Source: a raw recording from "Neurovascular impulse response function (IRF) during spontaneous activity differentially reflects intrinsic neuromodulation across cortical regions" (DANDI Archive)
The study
The authors image the dorsal cortex of awake, head-fixed mice by wide-field microscopy without any stimulus, recording neuronal calcium, a neuromodulator (norepinephrine or acetylcholine) and hemoglobin together, to ask whether neurovascular coupling depends on neuromodulation and arousal, and differs across regions.

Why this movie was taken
It is one of many spontaneous-activity runs, here in a female Thy1-jRGECO1a mouse with an acetylcholine sensor. Four panels show the same single hemisphere (front up, midline right), brighter meaning more: calcium (jRGECO1a dF/F, -5.3 to +8.0%), acetylcholine (GRAB-ACh dF/F, -3.0 to +4.0%), total hemoglobin (blood volume, -2.3 to +3.2 uM) and deoxyhemoglobin (-5.3 to +4.8 uM). Single cells are not resolved. Frames are 0.2 s apart (two averaged), 0 to 37.2 s; lightly smoothed, masked in black, spatial scale not recorded. Vessel outlines or dimming in panels 1-2 can be artefacts; ruler-straight lines are not tissue. Separate behaviour records: pupil clearly above its run median about 9-18 s; whisking raised about 7.5-15 s, and briefly near 26 and 34 s.

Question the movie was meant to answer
How do calcium, acetylcholine and hemoglobin signals vary over space and time, and do they relate to each other and to pupil size and whisking?

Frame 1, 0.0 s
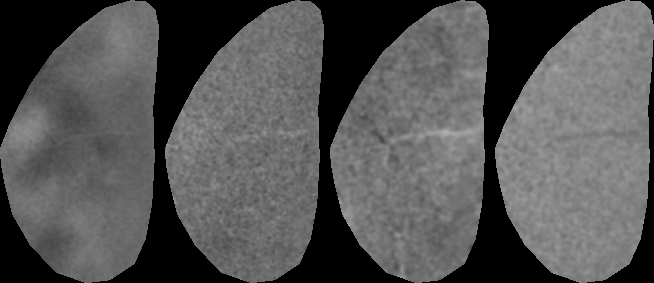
The dorsal cortex couples local neuronal activity to its blood supply while brainstem and basal forebrain systems set its arousal state. In this mouse, jRGECO1a reports calcium in Thy1-expressing neurons, mostly excitatory pyramidal cells, so each patch sums many cell bodies and processes. GRAB-ACh reports acetylcholine, released in cortex mainly by basal forebrain axons. From other work, active neurons and their neighbours signal arterioles to dilate; about a second later, blood volume rises and inflowing oxygenated blood washes out deoxyhemoglobin. The recording asks whether that sequence holds spontaneously, and whether acetylcholine and arousal alter it.

The cortex starts in a quiet but not silent state, ahead of the main whisking and pupil episode, although the pupil is already moderately wide (0.35 against a run median of 0.27). Calcium is uneven: neurons at the lateral edge, probably in lateral somatosensory cortex, are more active than the tissue just medial and posterior to them, and another low patch lies posterolaterally. Acetylcholine shows no comparable focus. Hemoglobin is near baseline in most tissue, without a clear counterpart to the calcium focus, perhaps because any response is still to come. A vessel running laterally from the midline holds extra total hemoglobin but slightly less deoxyhemoglobin, so it carries relatively oxygen-rich blood; one moment cannot tell a dilated artery from a vein receiving well-oxygenated blood, and slight tissue movement could also outline it.

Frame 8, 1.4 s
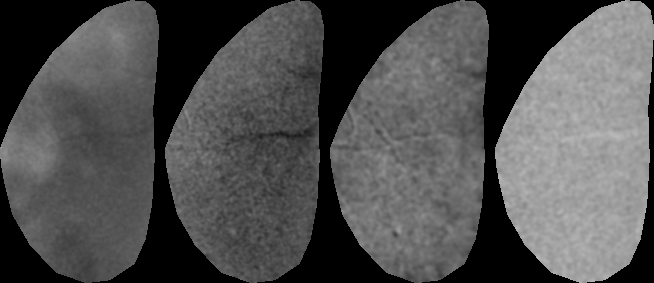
Groups of cortical neurons fire together in brief, shifting bursts while the blood supply changes slowly and broadly. The first lateral calcium focus is gone by 0.2 s, and a lateral band falls low at 0.4 s. A weak lateral patch returns at 0.6 s, then neurons in anterolateral cortex, probably motor or orofacial sensory, surge to about 5% at 1.0-1.2 s, joined by the lateral focus at 1.2 s. By 1.4 s only a weak lateral patch remains. Patches appearing in turn suggest local recurrent synchrony rather than one hemisphere-wide arousal signal.

Acetylcholine declines most in medial and posterior cortex; a faint anterolateral rise beside the calcium burst could be local release or optical crosstalk.

Deoxyhemoglobin rises about 2 uM across the hemisphere to a peak at 0.8-1.0 s, then eases, while total hemoglobin dips and recovers by 1.2 s. This probably reflects reduced inflow; it cannot be a response to the later bursts. The midline vessel goes from deoxyhemoglobin-poor to deoxyhemoglobin-rich in step with the tissue, and swings further than it. An artery, whose blood stays nearly saturated, should hardly do this, so the vessel is more likely a vein.

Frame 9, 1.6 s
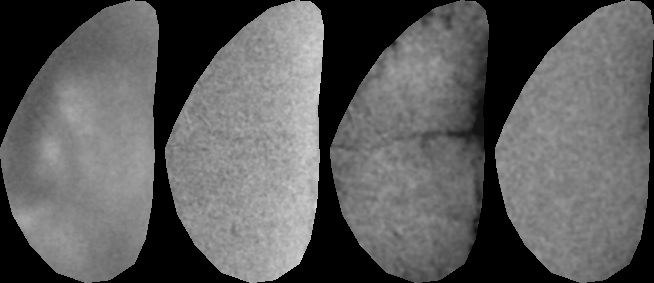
Cortical neurons shift from one lateral burst to a wider pattern. The lateral-edge focus fades and calcium rises in two patches just medial to it, probably in somatosensory cortex, and in a weaker posterolateral patch, over a broad medial and posterior increase. The separate foci still fit local recurrent synchrony, while the diffuse rise suggests a shared input or a common optical change.

GRAB-ACh rises about 2% across the hemisphere in one 0.2 s step, most toward the midline. A phasic basal forebrain volley could do this, and whisking averages slightly above its median in the 1.5 s that begins here, so a small arousal event is possible; the pupil is moderately wide but shrinking. However, total hemoglobin drops at the same moment along the midline and the transverse vessel. Less absorption or slight brain movement could brighten the sensor there, so release is not secure.

Deoxyhemoglobin falls about 1.5 uM everywhere without a matching rise in blood volume. A uniform step this quick is unlikely to be arteriolar dilation answering the earlier focal bursts; movement, perhaps of the body with the whiskers, is more plausible.

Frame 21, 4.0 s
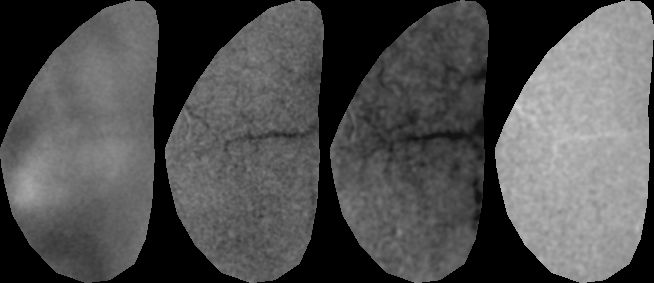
Neuronal assemblies keep trading activity around the lateral cortex, interrupted by one hemisphere-wide pulse, before the blood supply contracts. Calcium flattens at 2.0 s, then medial and posterior neurons rise together to about 3% at 2.2 s. GRAB-ACh jumps to 1.7% in the same 0.2 s, its highest so far, and both fall back at 2.4 s. Whisking is slightly raised in this stretch, so a brief arousal pulse fits, though crosstalk could also tie the two signals. Lateral and anterior patches rise by 2.8 s, and posterolateral neurons surge at 3.2 s as the lateral tissue just in front falls low. An anterolateral group fires at 3.6-3.8 s, then by 4.0 s neurons at the posterior end of the lateral edge are active and posterior cortex is low. Between pulses, this shifting still favours local network synchrony.

From about 3.2 s total hemoglobin falls, first in anterior and central cortex and along branching vessels, then strongly along the transverse vessel, while deoxyhemoglobin rises everywhere. Less blood carrying less oxygen fits arterial constriction or reduced inflow. Any dilation answering the calcium bursts is too small to stand out.

Acetylcholine signal declines broadly, which may reflect less release. However, the vessel goes from bright to dark in both the GRAB-ACh and blood-volume maps; reduced absorption alone would brighten the sensor, so overcorrection or movement may contribute.

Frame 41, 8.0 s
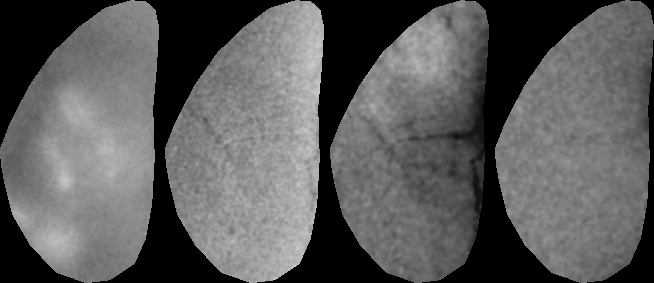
The cortex leaves its shifting local pattern as recorded whisking begins near 7.5 s. Until then, neurons along the anterolateral and lateral edge fire together at 4.6-5.0 s, anterior groups fire at 5.8-6.2 s, the anterolateral edge falls low by 6.6 s as the lateral focus rises, then it surges again at 7.4 s around a still-low patch. At 7.8 s calcium steps up across the hemisphere, and by 8.0 s the anterolateral surge has gone and patches in central, probably somatosensory, cortex are active with a posterolateral one, perhaps reflecting whisker and body feedback.

GRAB-ACh stays low centrally and posteriorly through 7.6 s, then rises hemisphere-wide in one 0.2 s step at 7.8 s, strongest toward the midline. Basal forebrain release at arousal onset now fits better than at 1.6 s, but blood volume drops along the midline and transverse vessel in the same step, so movement or reduced absorption may contribute.

Anterior blood volume rises by 8.0 s, which could be early dilation following the anterior surge, but deoxyhemoglobin falls about 1 uM everywhere in the 7.8 s step, too fast and uniform for that alone. The 4.0 s blood-volume dip recovered by 4.6 s, so the whole dip took about 1.5 s, faster than the 0.05-0.25 Hz band studied as vasomotion in awake mouse cortex [PMC12361817].

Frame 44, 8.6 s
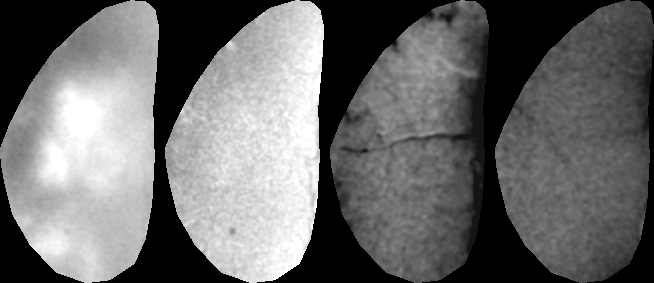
The cortex enters an aroused state, with strong sensory-area firing on top of a hemisphere-wide rise. Calcium climbs in every frame: the central patches merge into a broad rise at 8.2 s, neurons in a compact lateral patch, probably whisker barrel cortex, surge to about 7% by 8.4 s, and a larger patch in front and medial, perhaps limb somatosensory or motor cortex, reaches 8% at 8.6 s. The lateral edge lags at 1-1.5%. Ongoing whisking suggests sensory feedback and body movement recruit these areas, while the diffuse rise fits shared arousal input.

GRAB-ACh climbs through every frame, from 0.8 to 2.7%, without the calcium's foci. That spread fits widespread basal forebrain release, whose cortical axons track whisking in other work [PMC10238096]. It is not proof, because the climb also mirrors the deoxyhemoglobin fall, and jRGECO1a light can leak a few percent into this sensor channel [PMC11177117].

Deoxyhemoglobin keeps falling globally, but blood volume does not rise over the active patches, where dilation would still be due. Paired light and dark vessel edges and a persistent loss of midline blood volume indicate brain movement, so the global fall may be partly artefact. Anterior blood volume also eases slightly after 8.2 s, weakening my early-dilation reading.

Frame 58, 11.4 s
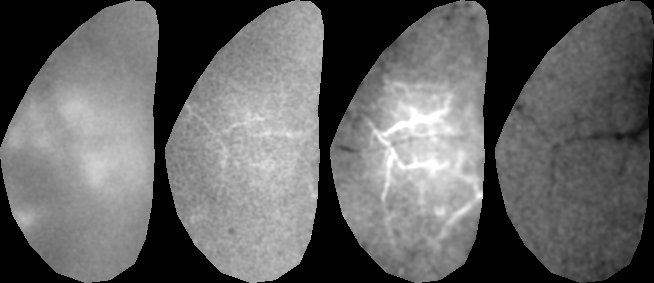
The cortex now mounts a clear blood-flow response beneath repeated strong bursts. Central neurons fire again at 9.2-9.6 s, calcium halves by 10.0 s but stays above baseline, and the strongest burst follows at 10.4-10.6 s, when the lateral patch and a wide medial area surge together. By 11.4 s activity has eased to about 2%.

A branching pial tree starts filling at 8.8-9.0 s, about 0.5 s after the first surge, and by 9.8 s holds some 1.3 uM more total hemoglobin than the tissue around it; volume in the surroundings peaks at 10.0 s. Its deoxyhemoglobin barely differs from its surroundings, as expected of arteries. The timing fits arteriolar dilation. Filling reaches posterior branches beyond the strongest calcium patches, so conducted dilation or a shared arousal drive probably adds to local coupling. The posterior branches then recede, while central and anterior branches stay full through the renewed firing.

The transverse vessel loses deoxyhemoglobin without gaining blood volume, as expected of a vein draining oxygen-richer blood.

GRAB-ACh stays raised at about 1.3-2.9%, with peaks at 8.6, 9.2 and 10.4 s that coincide with calcium bursts and with dark midline edges in blood volume. Movement and crosstalk therefore weaken my sustained-release claim; its vessel outlines probably reflect imperfect hemoglobin correction.

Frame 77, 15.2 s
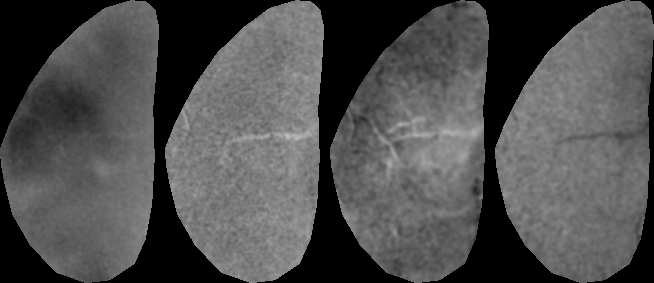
The cortex fires a further series of strong but weakening bursts, then falls quiet as whisking ends. A central patch leads at 11.6 s, and by 12.0 s neurons across central and medial cortex, probably limb and trunk areas, surge with the lateral, probably barrel, patch, which suggests a body movement. This is slightly weaker than the 10.6 s burst. Calcium eases by 12.6 s, rebounds at 13.0 and 13.6 s, and the lateral patch stands out at 13.8-14.0 s. By 15.2 s anterolateral and lateral neurons are well below baseline, perhaps through lost sensory feedback or post-burst inhibition.

GRAB-ACh peaks at 2.7% with the 12.0 s burst, strongest centrally, and at 2.5% with the 13.0 s one, then returns almost to baseline by 15.2 s while the pupil is still large. Release tracking movement rather than pupil size fits, but crosstalk or movement could contribute.

Blood flow does not simply scale with firing. The arterial tree stays fuller than its surroundings until about 14.4 s and then drains. Volume in tree and tissue falls together at 12.4-13.4 s, recovers by 14.6 s, about a second after the 13.0-13.6 s bursts, then falls again by 15.2 s. Deoxyhemoglobin partly recovers, as expected when inflow wanes. The transverse vessel stays deoxyhemoglobin-poor but gains blood volume, which could be passive filling of a vein.

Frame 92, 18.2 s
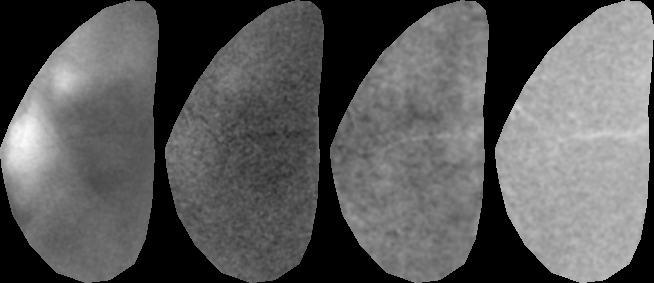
The cortex slips out of the aroused state and back to trading local bursts. Central and medial neurons rise broadly at 15.6 s while the lateral edge stays low; lateral neurons then fire at 16.2 s. Anterolateral, probably motor or orofacial, neurons surge to about 6% at 17.4 s and again at 17.8-18.0 s while lateral tissue is deeply low, with a weak posterolateral patch between them at 17.6 s. At 18.2 s the large lateral group fires at almost 7% beside the fading anterolateral focus and low medial cortex. With no raised whisking recorded, this resembles the pre-arousal pattern and favours local network synchrony.

GRAB-ACh falls over about 3 s to 1% below baseline, most in central and medial cortex, although the pupil is still wide (about 0.4) until 18 s. Waning basal forebrain release fits, with the pupil recovering more slowly. The transverse vessel's sensor contrast often mirrors its deoxyhemoglobin, so imperfect correction probably contributes.

Central blood volume rises again at 16.2-16.8 s, about a second after the medial activity and plausibly dilation following it, then fades by 18.2 s. Deoxyhemoglobin climbs to 16.0 s, partly in a large step at 15.6 s, dips, then rises again everywhere; reduced inflow may explain the rises, but the fastest global step suggests movement. Any flow response to the lateral surge is still due.

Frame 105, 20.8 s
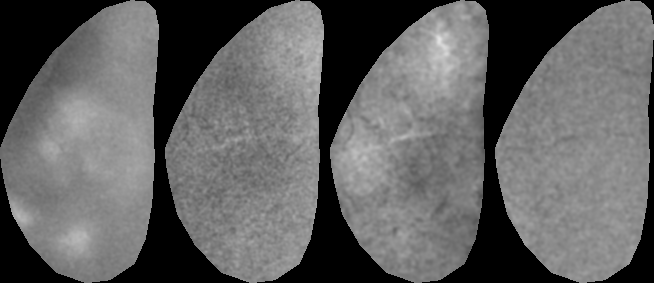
The cortex, now out of the main arousal episode, shows its clearest local neurovascular coupling so far. The 18.2 s lateral burst collapses by 18.6 s. Lateral somatosensory neurons fire again at 18.8 and 19.2-19.6 s, with anteromedial, probably motor, neurons rising alongside them to 19.6 s, as connected areas might. Activity moves forward along the lateral edge at 19.8-20.0 s, drops at 20.2 s, and the same lateral and anteromedial pair fires once more at 20.4-20.6 s before central and posterolateral patches take over by 20.8 s.

Blood volume rises in both matching places: lateral tissue and an anterior pial branch fill from 20.0 s to about 1 uM above baseline and stay full at 20.8 s, while the less active posteromedial cortex stays low. A lag near 1 s after the 19.2-19.6 s firing fits arteriolar dilation, although the 18.2-18.8 s bursts may also have driven the lateral filling. Deoxyhemoglobin changes only globally, with no washout localised to these patches.

GRAB-ACh broadly resembles calcium, lateral and anterior at 19.6 s, then widespread and strongest anteromedially at 20.8 s. Release may accompany firing, but crosstalk is plausible, and the last rise follows a sudden global deoxyhemoglobin fall at 20.6 s with slight loss of midline blood volume, suggesting movement.

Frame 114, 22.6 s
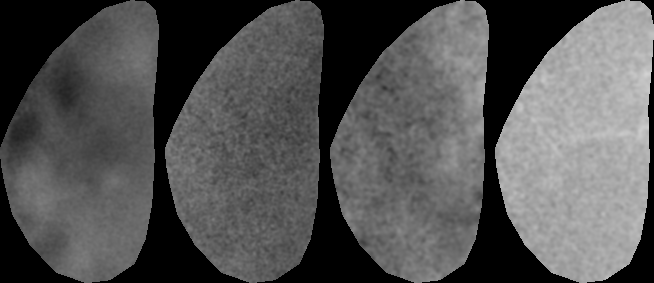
The hemisphere's blood-flow response runs its course as cortical neurons drop into a quieter phase. Central and posterolateral calcium patches merge into a broad central-medial rise by 21.2 s. The same central tissue is low by 22.0 s, suggesting a shared pause after firing. Lateral-edge neurons remain active, then an anterolateral focus fires at 22.4 s and is replaced by low patches at 22.6 s.

Blood volume in the lateral tissue and anterior pial branch stays high until 21.4 s, then drains by 22.0-22.4 s. Deoxyhemoglobin falls most along converging vessels at 21.2-21.6 s, over a second after arterial filling began, then rises everywhere as volume falls. This fits oxygen-rich blood reaching veins, then inflow waning, and strengthens the vein reading of the transverse vessel. Paired vessel edges at 21.2 s show that movement also contributes.

GRAB-ACh stays slightly raised, about 0.5%, to 21.4 s, then declines, most medially. Whisking is slightly above its median here and the pupil a little wider, so a small arousal event with brief release is possible, but the sensor's bright vessels mirror low deoxyhemoglobin, so imperfect correction probably contributes.

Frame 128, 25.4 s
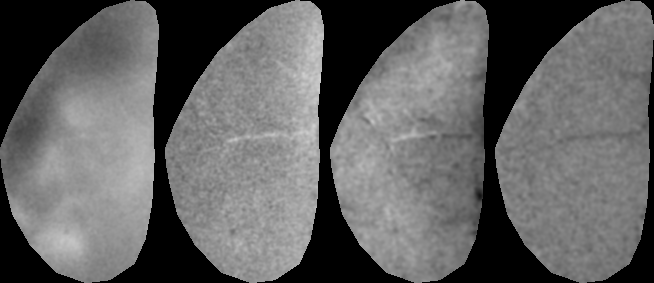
The cortex fires two more lateral bursts, fills with blood, then shifts toward a broader, possibly aroused state. At 23.2 s lateral-edge neurons fire at up to 6% with anterolateral, anteromedial and posterolateral patches, then quieten. A large lateral group, probably face and barrel somatosensory cortex, surges again at 24.0 s while posterolateral tissue falls low. The burst shrinks to the edge by 24.4 s, a patch just medial fires at 25.0 s, and central, medial and posterolateral neurons rise together by 25.4 s.

Lateral and anterior blood volume climbs from 23.4-23.6 s, before the 24.0 s burst but just after the 23.2 s one, so the earlier burst is a plausible trigger. Lateral filling reaches about 1.2 uM at 25.0 s, a second after the second burst, fitting local dilation. Deoxyhemoglobin eases meanwhile, as expected with fresh inflow. The transverse vessel goes from deoxyhemoglobin-rich to poor, like a vein, and fills alongside the tissue, perhaps passively.

GRAB-ACh is low until 24.8 s, most medially, then rises widely to 25.4 s, most at the midline, around the onset of the brief whisking near 26 s. Basal forebrain release is plausible, but the midline's abrupt blood-volume loss and a 1.5 uM global deoxyhemoglobin drop at 25.2 s suggest movement.

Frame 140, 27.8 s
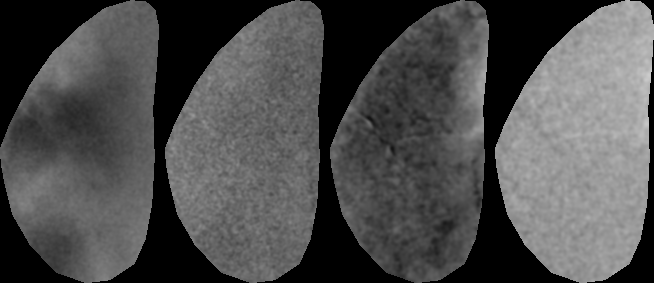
The cortex completes a hemisphere-wide flow response, then loses blood despite renewed firing. As the broad calcium rise fades, blood volume climbs across the tissue at 25.8-26.2 s, plausibly dilation following the 24.0-25.4 s activity, though so widespread a rise suggests arousal drive too. Deoxyhemoglobin reaches its low at 26.6-26.8 s, most clearly in branches converging on the transverse vessel, which runs to the midline. Volume first, then oxygen-rich blood in converging branches, makes this vessel most likely a vein; its own filling may be passive distension.

During the brief whisking, central and lateral sensory neurons surge at 26.6-27.0 s, then an anterolateral focus fires at 27.4 s as posterolateral tissue falls low. By 27.8 s central cortex is quiet, blood volume is more than 1 uM below baseline except near the anterior midline, and deoxyhemoglobin has risen from its low back past baseline. Reduced inflow fits, so this surge gains no clear flow response.

GRAB-ACh peaks at 26.6-27.0 s, then drops, while the pupil widens only as the whisking ends. Whisking-linked release is plausible, but the signal mirrors deoxyhemoglobin even in vessels, so imperfect correction contributes. The 25.4 s rise did not last, weakening my release reading there.

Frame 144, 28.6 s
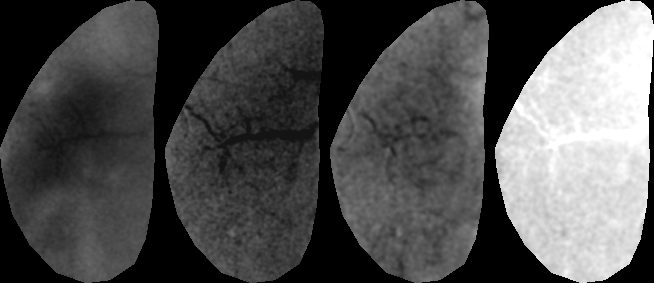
The hemisphere's blood keeps losing oxygen while cortical neurons stay quiet and fall lower still. Deoxyhemoglobin climbs everywhere by about 3 uM over 0.8 s, continuing a steady ramp, first in the transverse vessel and an anteromedial branch, then by 28.4 s in the converging lateral branches. Such strong desaturation supports veins; trunk before branches probably reflects thicker blood in the trunk rather than blood arriving from upstream.

Blood volume bottoms at 28.0-28.2 s and then begins to recover in lateral and posterior tissue, staying reduced in central branches. A fall in inflow could explain this if venous oxygen lags volume by about half a second, as transit through the tissue would make it; venous pooling or a breathing change could add to it. Breathing rate alters oxygenation across mouse cortex in other work [PMC6893036], but was not among the behaviour records given.

Central cortex is already low at 27.8 s and dips further, to about 5% below baseline, at 28.6 s, while posterior and small lateral-edge groups stay near baseline at 28.2-28.4 s. The transverse vessel also darkens in the calcium map, so part of this dip may be absorption rather than silence.

GRAB-ACh falls widely, but its dark vessels copy the deoxyhemoglobin map, so imperfect correction probably explains much of the drop; waning release remains possible.

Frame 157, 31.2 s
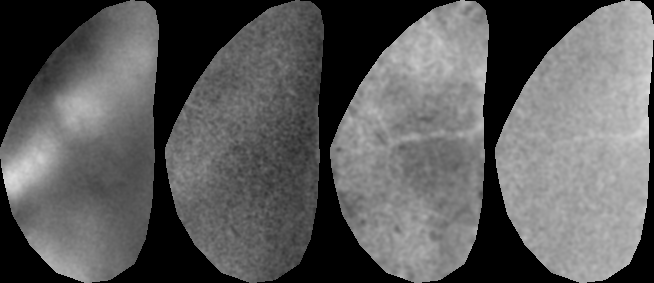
The hemisphere refills with oxygen-richer blood while lateral cortex swings from silence into repeated bursts. Lateral neurons fall about 5% below baseline at 29.0 s while the anterolateral edge stays near baseline. The lateral group surges at 29.8-30.0 s, the anterolateral edge fires at 30.2 s as the lateral group fades and goes low at 30.4-30.6 s, and the lateral group surges again at 30.8 s. By 31.2 s it shifts posteriorly and a second, probably somatosensory, patch joins anteromedially. This alternation suggests local excitation and inhibition passing activity between connected areas.

Blood volume rises from 28.6 s and levels off near 29.4 s, before the lateral bursts, mainly anteriorly and posteriorly. Deoxyhemoglobin peaks at 28.8 s, then falls everywhere. Recovering inflow fits; local firing cannot easily explain so global a change. The transverse vessel fills visibly from 30.0 s, after tissue, while still slightly deoxyhemoglobin-rich, which supports a vein. Lateral volume starts to climb again from about 30.8 s, roughly a second after the first lateral burst.

GRAB-ACh recovers towards baseline, least medially, and its dark vessels vanish as deoxyhemoglobin contrast fades. Imperfect correction therefore probably explains much of this recovery, without needing renewed release.

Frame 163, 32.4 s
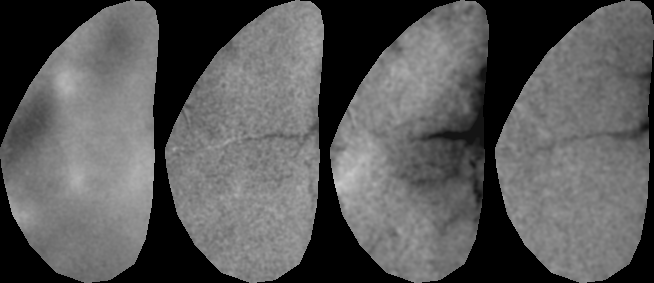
The lateral cortex gains local blood flow after its bursts, then a sudden hemisphere-wide change overtakes it. Lateral, probably barrel, neurons peak at 31.4 s and fade; anterolateral, probably motor or orofacial, neurons fire intensely at 31.8 s, then collapse as the lateral group rises again at 32.0 s. This alternation still fits connected local networks. By 32.4 s calcium is diffuse, with the lateral edge low.

Lateral blood volume, already climbing, rises further to about 1.1 uM by 32.0-32.2 s, roughly a second after the 30.8-31.4 s firing, consistent with arteriolar dilation. The transverse vessel meanwhile loses its extra deoxyhemoglobin while staying full, as a vein receiving oxygen-richer blood would.

At 32.4 s, in one 0.2 s step, the midline and medial vessel lose blood volume, deoxyhemoglobin falls nearly 2 uM everywhere and GRAB-ACh rises 1.4%. Basal forebrain release is possible before the whisking near 34 s, but movement or abrupt emptying of midline veins could produce this pattern, as at 1.6, 7.8 and 25.2 s. Earlier faint sensor patches follow the calcium bursts, so crosstalk or local release remains possible.

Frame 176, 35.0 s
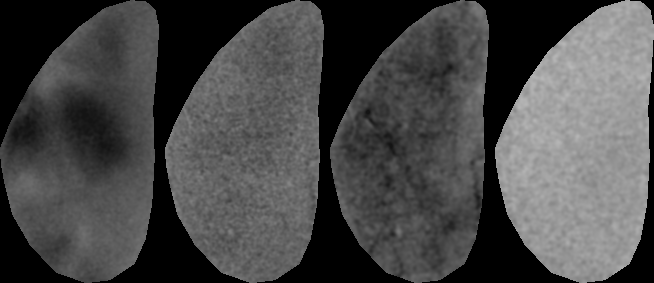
The cortex fires a broad burst just ahead of the brief whisking near 34 s, fills with oxygen-richer blood, then falls quiet. Neurons in a broad central and medial area, probably somatosensory, surge to 6-7% with a posterolateral group at 32.6 s and stay active to 33.0 s. The central-lateral part fires again at 33.4-33.8 s. Calcium then drops across the hemisphere at 34.4 s and central cortex is about 5% below baseline by 35.0 s, suggesting a post-burst pause as at 22.0 s.

Pial branches and surrounding tissue fill by 33.0-33.6 s, plausibly dilation after the 32.6 s burst, while deoxyhemoglobin falls everywhere, most in the transverse vessel and its converging lateral branch, as in veins receiving oxygen-richer blood. From 33.6 s deoxyhemoglobin climbs in a steady ramp of about 4 uM, and by 35.0 s blood volume is 1 uM below baseline. This fits waning inflow, and the gradual course argues against a movement artefact.

The midline volume loss at 32.4 s largely reverses by 32.8 s and returns by 33.6 s, favouring movement. GRAB-ACh peaks hemisphere-wide at 33.4-33.6 s and returns to baseline by 34.4 s; whisking-linked release fits, but its bright veins again mirror low deoxyhemoglobin, so imperfect correction contributes.

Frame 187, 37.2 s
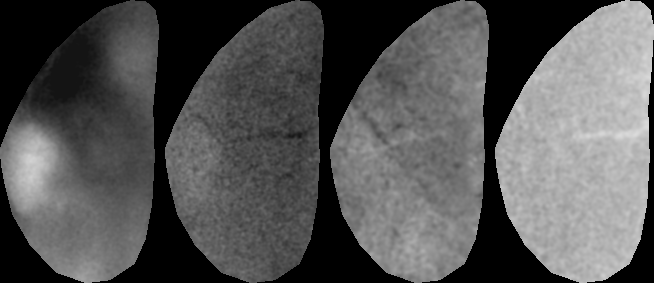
The cortex leaves the whisking-linked burst for a deoxygenated state, while lateral networks swing between silence and firing. Lateral neurons fall far below baseline at 35.4 s and a broad anterolateral-central area follows by 36.0 s, the lowest hemisphere-wide calcium of the recording at about -3.5%. The lateral group, probably barrel and face cortex, then fires at 36.4-36.6 s, falls low again at 36.8-37.0 s and surges at 37.2 s beside still-silent anterolateral cortex. Without raised whisking recorded, this again favours local excitation and inhibition.

Deoxyhemoglobin peaks near 2.5 uM at 35.6 s and stays raised, strongest in the transverse vessel and converging branches at 35.8-36.0 s, supporting veins. Blood volume recovers from 35.0 s, though incompletely in central and anterolateral cortex. Volume turning about half a second before deoxyhemoglobin fits blood transit; the slow decline afterwards leaves room for slow flow with continued oxygen extraction, as at 28.6 s. Any flow response to the final surge falls after the recording.

GRAB-ACh drops until 36.0 s, with dark veins copying deoxyhemoglobin, so waning release and imperfect correction are hard to separate. A lateral sensor patch at 37.2 s matches the calcium surge, suggesting crosstalk or local release.

